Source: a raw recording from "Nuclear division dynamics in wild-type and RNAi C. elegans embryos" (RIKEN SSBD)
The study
A collection of 3D time-lapse DIC recordings of early C. elegans embryos, either wild type or with one gene silenced by RNAi, made to measure nuclear division dynamics.

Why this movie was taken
It is one of the wild-type (N2) recordings, with no gene silenced, and was not selected for any particular event. Imaging is label-free DIC: there is no fluorescent marker, and grey levels show optical relief, not the amount of any molecule. The six panels (three across, two down, in reading order) are six focal planes of the same embryo, 3.5 µm apart, so a nucleus can pass from one panel to the next; they are not six embryos. Anterior is not marked. There are 180 frames, 40 s apart, from 0 to 119.3 min of recording; time since fertilisation is not recorded. The stated scale is 0.158 µm per pixel, but frames were shrunk, and it is unclear whether this refers to the shrunk size. Each frame was divided by its median brightness, so overall brightness changes between frames cannot be interpreted. Five frames are missing and appear black; these are not biological events.

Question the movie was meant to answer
When and where do nuclei divide in an untreated early embryo, and how are they positioned over time?

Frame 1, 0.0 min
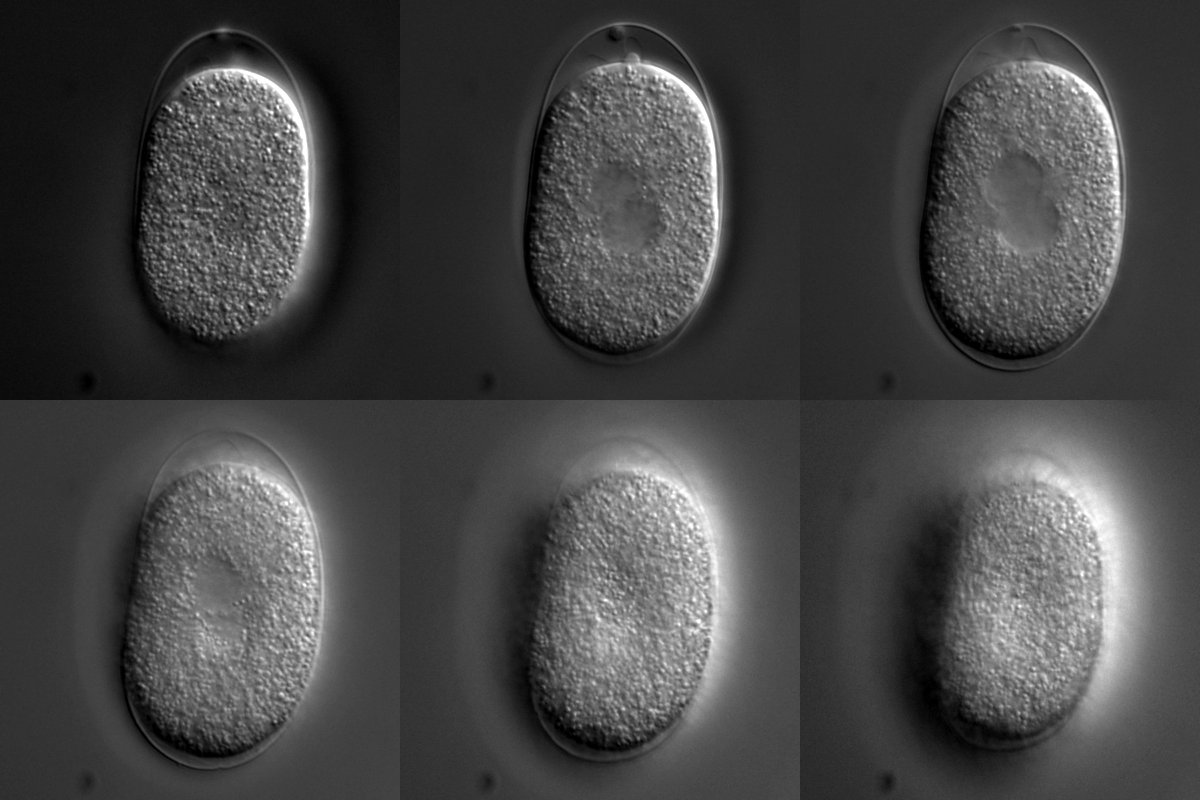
The *C. elegans* zygote is a single large cell inside a stiff eggshell, and it carries everything needed for its first divisions. Its cytoplasm is packed with yolk and lipid granules, which give the rough DIC texture; nuclei exclude them and so appear smooth. After fertilisation, the sperm's centrosomes organise microtubules that bring the maternal and paternal pronuclei together. Dynein pulling on those microtubules then centres and rotates the complex. PAR proteins polarise the cortex, so the first spindle is normally pulled toward the posterior, giving a larger AB and a smaller P1 cell. In this unperturbed embryo, the recording follows when nuclei divide and where they sit across depth.

The embryo is still one cell, with no cleavage furrow in any plane. Two smooth, abutting lobes near mid-length, clearest in the third plane and extending into its neighbours, are most likely the pronuclei, already met and close to centred. They lie obliquely to the long axis. No elongated spindle is evident, so the zygote is probably in late prophase, shortly before mitosis, though DIC cannot show chromosome condensation. A small body on the cell surface, within the wide gap under one end of the eggshell, is probably a polar body. It tentatively marks that end as anterior, which an asymmetric first division could test.

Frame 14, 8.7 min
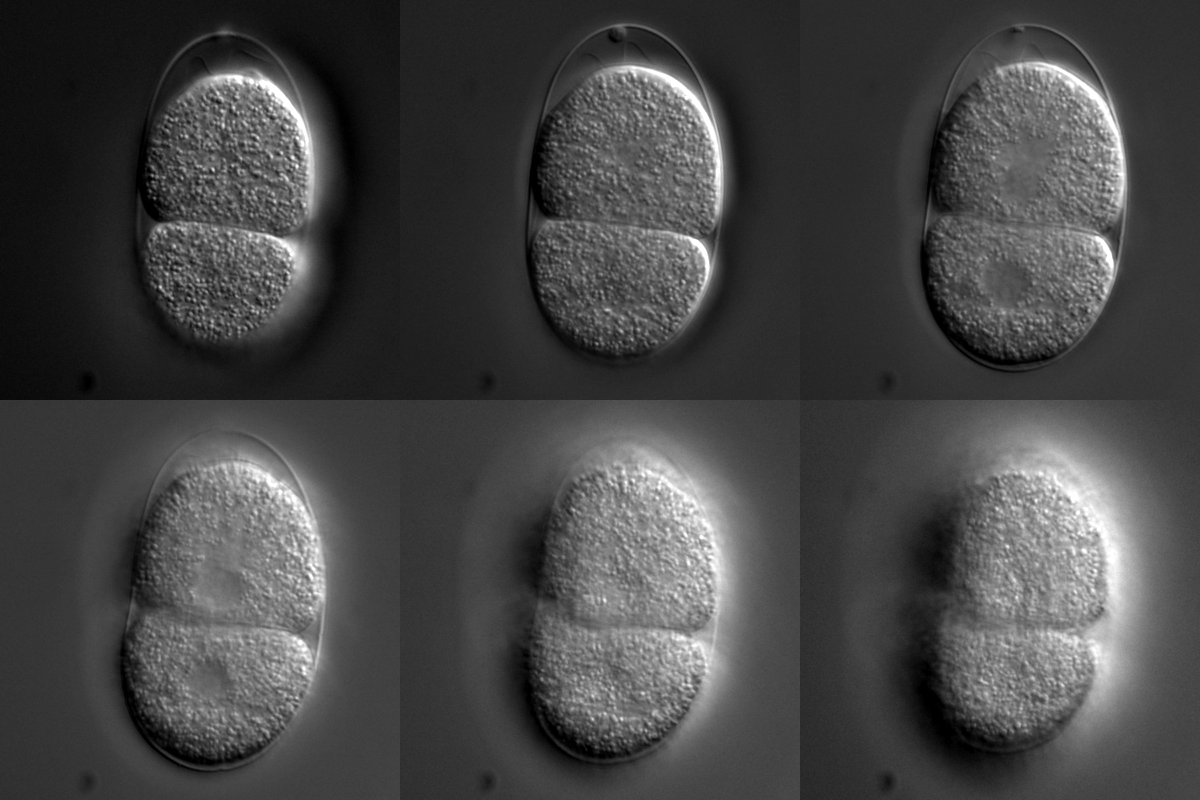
The zygote has completed its first mitosis and cytokinesis, producing two unequal cells that have already rebuilt their nuclei. By 1.3 min the pronuclear outlines were fading, and by 2.7 min a smooth, lengthwise zone had replaced them, consistent with nuclear envelope breakdown and an aligned spindle. At 6.0 min a furrow was cutting across the elongated division apparatus, probably driven by a contractile actomyosin ring positioned by spindle signals. A complete boundary was in place by 7.3 min.

The cell on the polar-body side is larger, supporting the anterior assignment: it is AB, the other P1. Stronger cortical pulling on the posterior spindle pole is known to cause this asymmetry. A transverse smooth band in posterior P1 at 6.0–7.3 min may be its flattened centrosomal region, a shape this pulling produces.

Smooth nuclei now occupy the third and fourth planes, AB's lying toward the new boundary and P1's near mid-cell. Both cells are probably in interphase, replicating DNA without a long growth phase.

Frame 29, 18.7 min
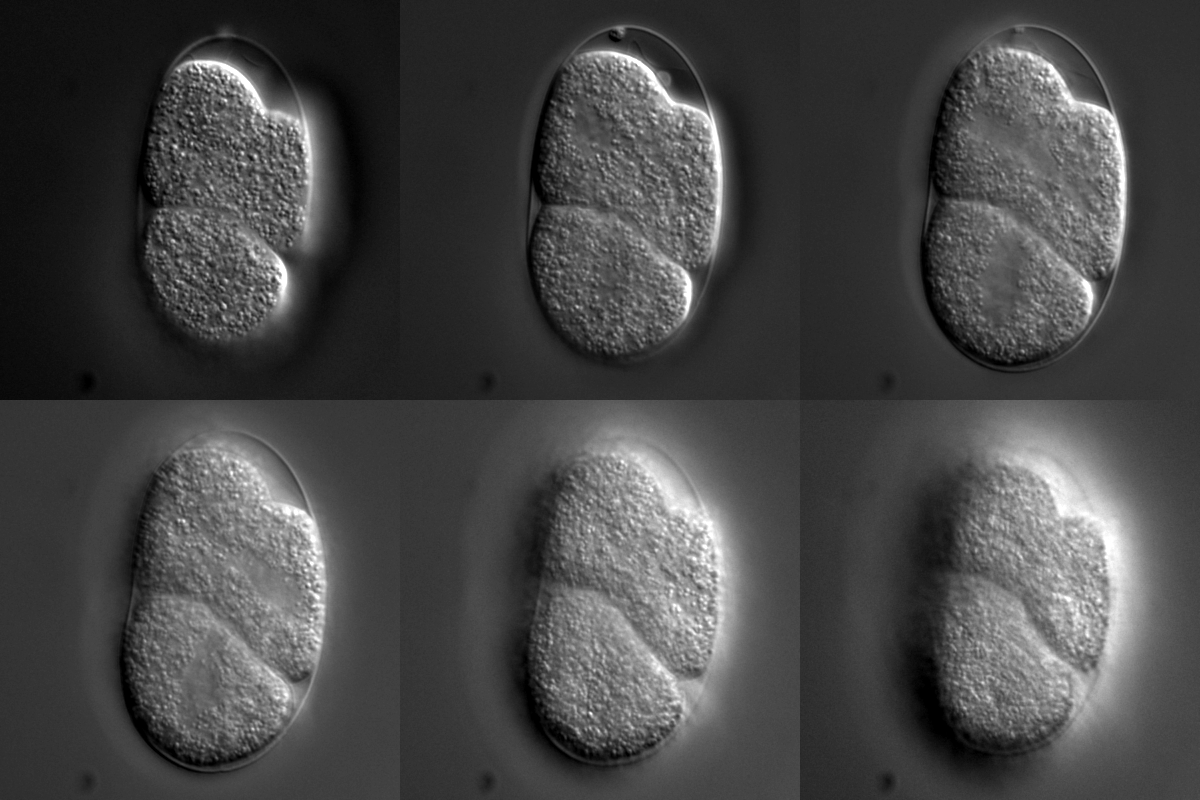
AB has entered mitosis ahead of P1 and is now dividing, so the two cells' cycles are already out of step. AB's nucleus moved from near the boundary to mid-cell and enlarged by 12.0–15.3 min. P1's nucleus sat posteriorly at 12.0–13.3 min, then shifted back toward AB by 15.3 min, which may be the known movement of its nucleus–centrosome complex that aligns its spindle. Both cells rounded, leaving a waist between them. By 17.3 min AB's nuclear outline had given way to a transverse smooth zone, while P1's nucleus was still round.

AB then elongated obliquely and began to furrow from its free side; cytokinesis is incomplete. The tight eggshell probably forces its lengthening spindle to tilt, pushing one half alongside P1. That half should become ABp, marking the future dorsal side. P1's nucleus has now lost its round edge, suggesting envelope breakdown. P1's delay is known to reflect unequal mitotic activators, including PLK-1, and stronger checkpoint signalling.

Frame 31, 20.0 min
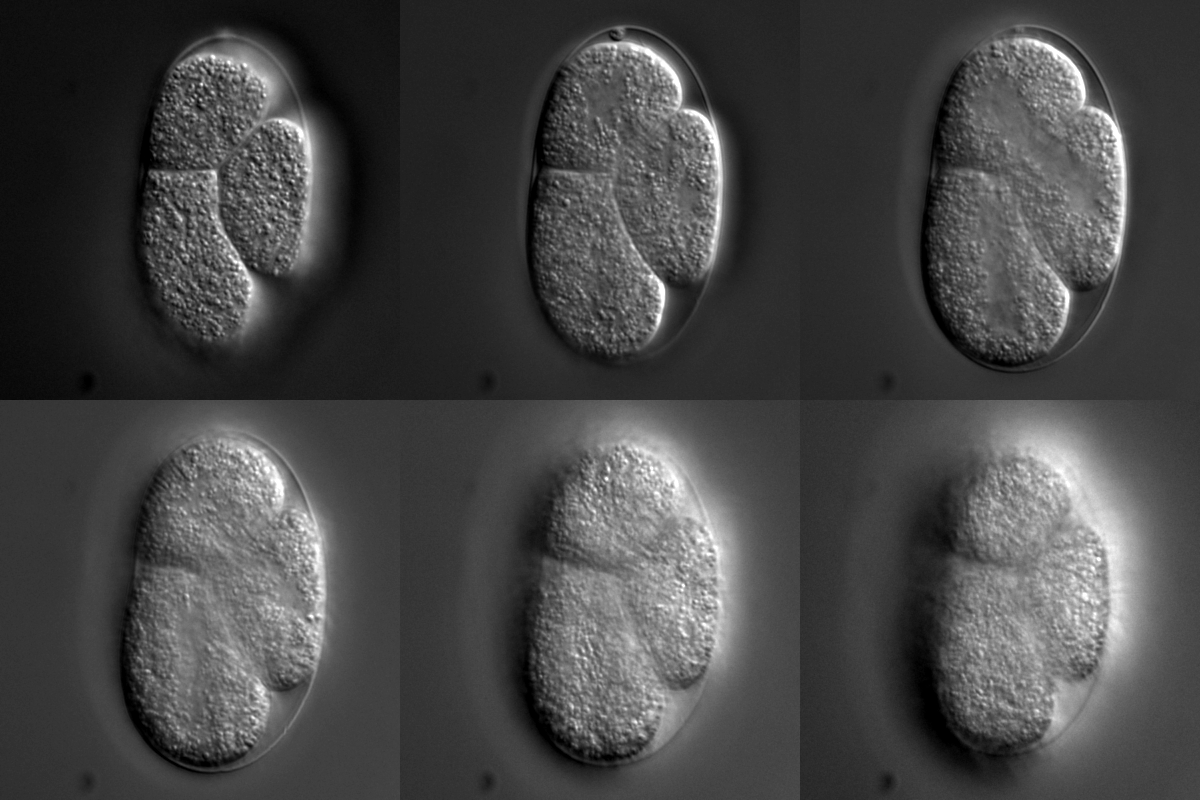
AB is finishing cytokinesis, while P1, about a division stage behind, is stretching along the long axis with its spindle probably aligned that way. In the shallowest plane a boundary already separates ABa from ABp, and the deepest plane also shows them as distinct lobes. In the middle planes an oblique, faintly fibrous zone still joins them, probably the spindle midzone. The ring therefore seems to be closing from the surface toward the spindle remnant. Smooth patches in each half may be centrosomal regions or reforming nuclei, but neither has a clear nuclear outline.

ABp has slid posteriorly along P1, as AB's elongation inside the rigid shell would drive. P1 has narrowed and lengthened, and its contact with ABa has flattened and moved anteriorly. Its smooth zone is now drawn out lengthwise, supporting envelope breakdown and suggesting a spindle near metaphase or anaphase. P1 has no furrow yet. This packing would let its anterior daughter, EMS, touch both AB daughters.

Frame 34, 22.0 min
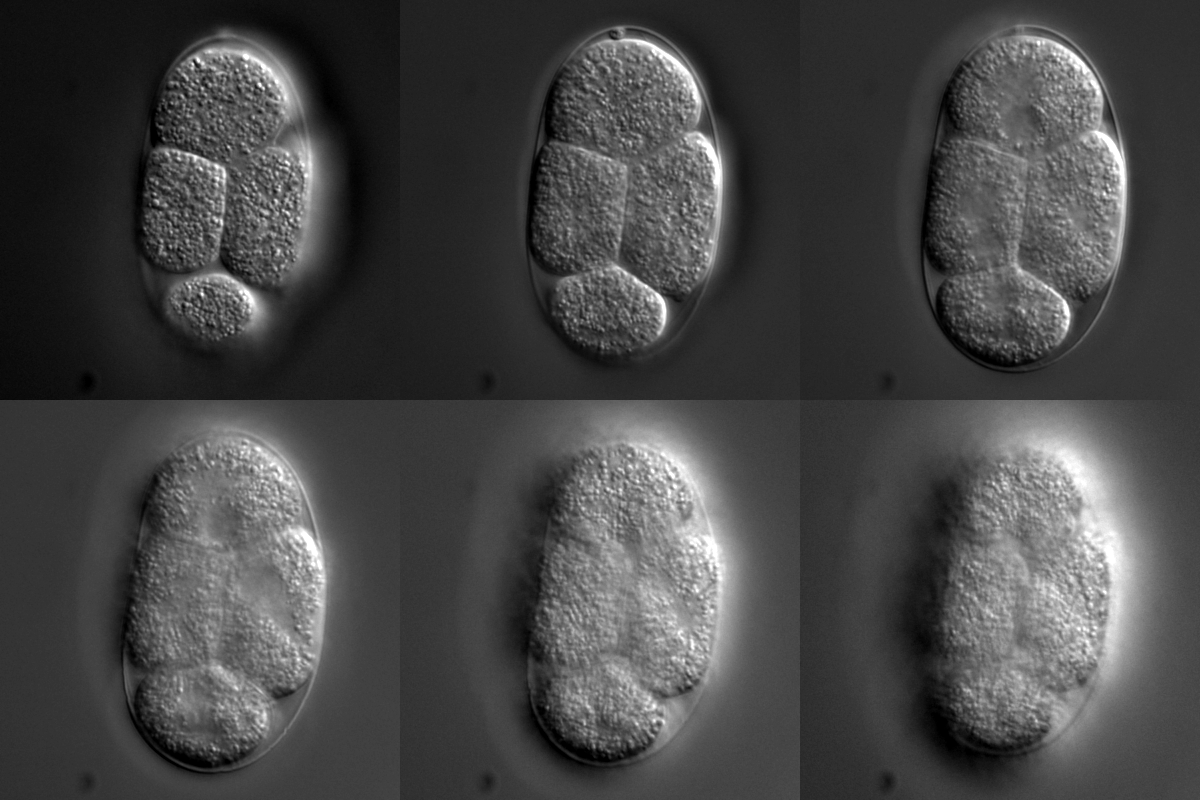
P1 has almost finished a second unequal division, bringing the embryo to its four-cell arrangement: ABa, ABp, EMS and P2. P1 was still elongating at 20.7 min; by 21.3 min a deep furrow crossed it, with a smooth lengthwise strip, probably the spindle midzone, still joining the halves in the third plane. At 22.0 min the boundary is sharp in the shallower planes, though DIC cannot show whether final abscission is done. P2 is visibly smaller than EMS, as expected from renewed PAR polarity and stronger posterior spindle pulling. The transverse smooth band in P2 may be its flattened centrosomal region, like the one seen in P1.

ABa has rounded and spread across the anterior end, and its smooth central zone beside ABp probably marks a reforming nucleus. EMS is wedged among the other three cells, and ABp's posterior end now touches P2. In other work, P2 uses these contacts to signal through Notch to ABp and Wnt to EMS; this movie shows only the contacts.

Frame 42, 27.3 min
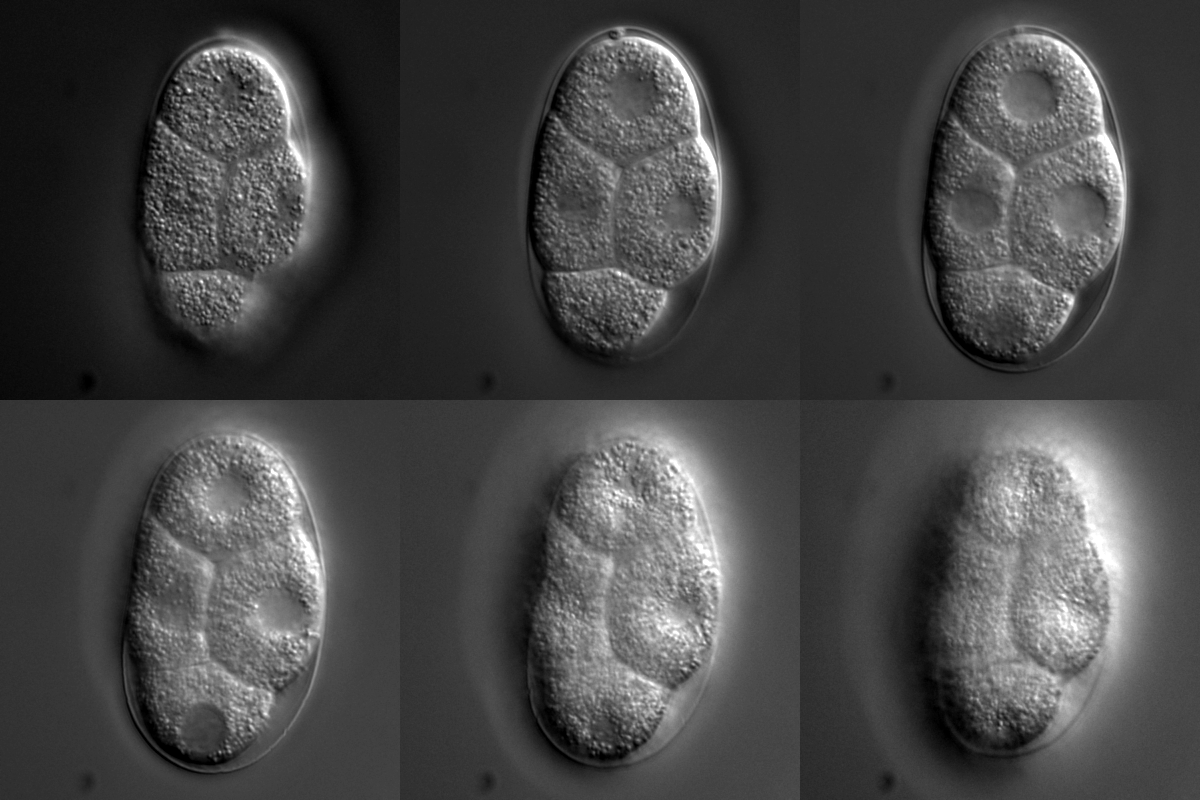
The embryo is now in four-cell interphase: all four cells have rebuilt their nuclei, in the order their mothers divided. Clear round nuclei appeared in ABa and ABp by about 24.0 min, while those of EMS and P2 became distinct only at roughly 25.3–26.7 min. The AB pair's lead over the P1 pair has therefore carried through, which supports the cell identities given earlier. The nuclei then grew, probably by importing protein and expanding their envelopes as DNA replicates. ABa's and ABp's nuclei are now the largest. P2's is smaller and lies in the fourth plane near its posterior end, whereas the other three are sharpest in the third.

The cells have also lost their mitotic roundness and pressed together. ABa, ABp and EMS now meet in a Y-shaped junction, and P2's anterior face has flattened broadly against its neighbours. Falling cortical tension and cadherin-based adhesion probably drive this, within the confining eggshell. Wider contacts should favour signalling from P2, which DIC cannot show. No cell has begun its next division.

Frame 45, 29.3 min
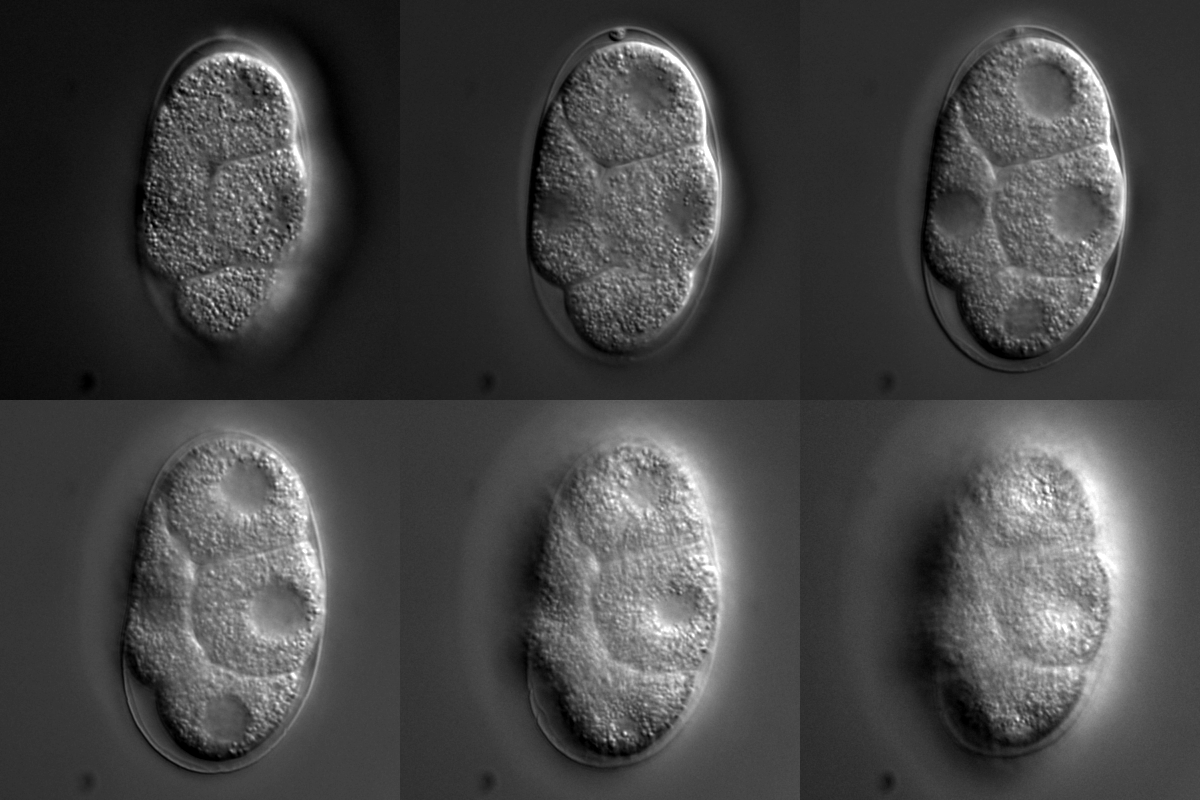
The four cells have kept their interphase nuclei but are rearranging inside the eggshell. ABp has bulged toward EMS and spread across more of P2's anterior face, while P2 has swung toward ABp's side. The free space at the shell has therefore switched from beside ABp to the angle between EMS and P2. EMS now looks narrower, and ABa reaches farther along its flank. The shift built up steadily from 28.0 min, so it is a real movement, not flicker.

Softened cortices and adhesion to neighbours probably let the cells slide into this packing. A slight roll of the embryo within the shell could contribute, because P2's nucleus has also risen enough to appear in the third plane. P2's nucleus has moved slightly forward from the posterior end too, perhaps as its centrosomes begin to centre it.

ABp's wider contact with P2 would suit Notch signalling, which remains unseen here. All four nuclei are still round, with no sign of envelope breakdown.

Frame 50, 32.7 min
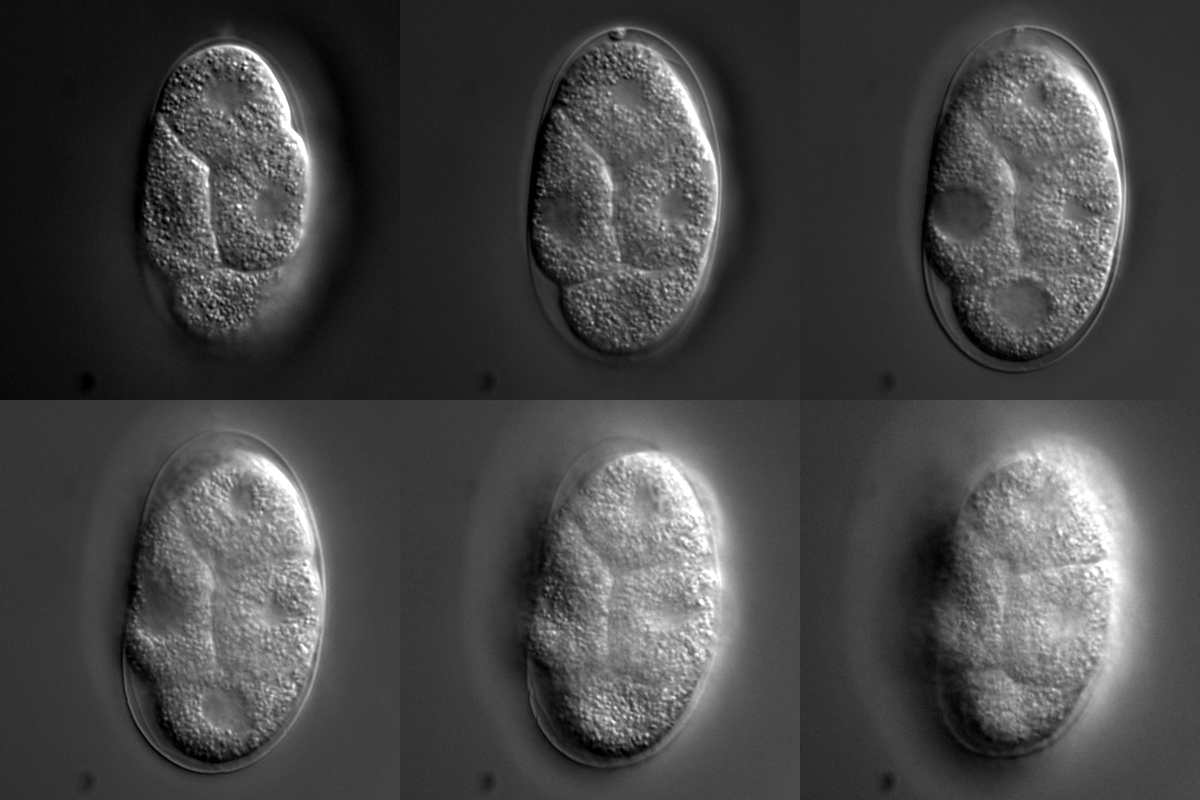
ABa and ABp have entered mitosis almost together, while EMS and P2 remain before envelope breakdown, so the AB lineage still leads. ABp's nuclear edge was softening by 30.7 min and ABa's soon after. By 32.0–32.7 min both large nuclei had been replaced by smaller smooth zones, which recur through several planes, including the shallowest. That pattern fits spindles seen nearly end-on, probably in metaphase or anaphase. With ABp dorsal and EMS ventral, the viewing axis is roughly left–right, the usual axis of these divisions. A cleavage furrow would then lie nearly parallel to the focal planes and be hard to see, so cytokinesis cannot be judged yet.

Both AB cells have become clearer in the shallowest plane, and their mutual boundary is now sharp in the deepest, suggesting they are rounding or stretching in depth. EMS's boundary with them has straightened. EMS's and P2's nuclei have kept growing, and P2's has moved slightly forward, probably continuing its centring.

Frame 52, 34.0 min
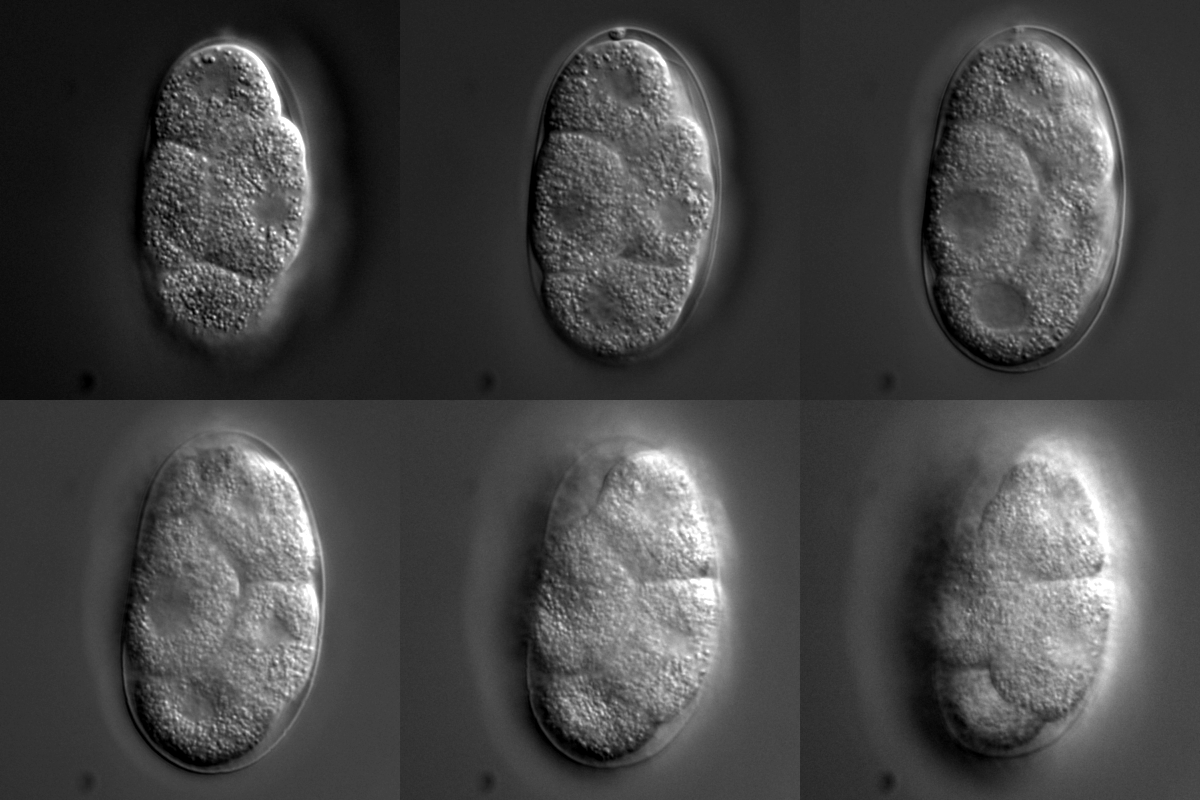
ABa and ABp are now probably in cytokinesis, splitting mainly along the left–right viewing axis, while EMS and P2 remain in interphase or prophase. In the third and fourth planes ABp has thinned to a curved band and EMS has bulged into the space, yet both AB cells stay broad in the shallowest and deepest planes. That is the shape expected if contractile rings are pinching both cells at mid-depth; closed furrows are not visible.

The ABa–ABp boundary has shifted anteriorly in the shallowest plane and posteriorly in the deepest, so the two future daughter pairs are skewing. In wild-type embryos chiral cortical flow skews these divisions, moving the left daughters anteriorly. The shallow side would then be left, if the image is not mirrored and the planes run from the viewer inward.

EMS's nucleus has moved inward, P2 has shifted ventrally and closed its gap beside EMS, and both nuclei remain round, without clear envelope breakdown.

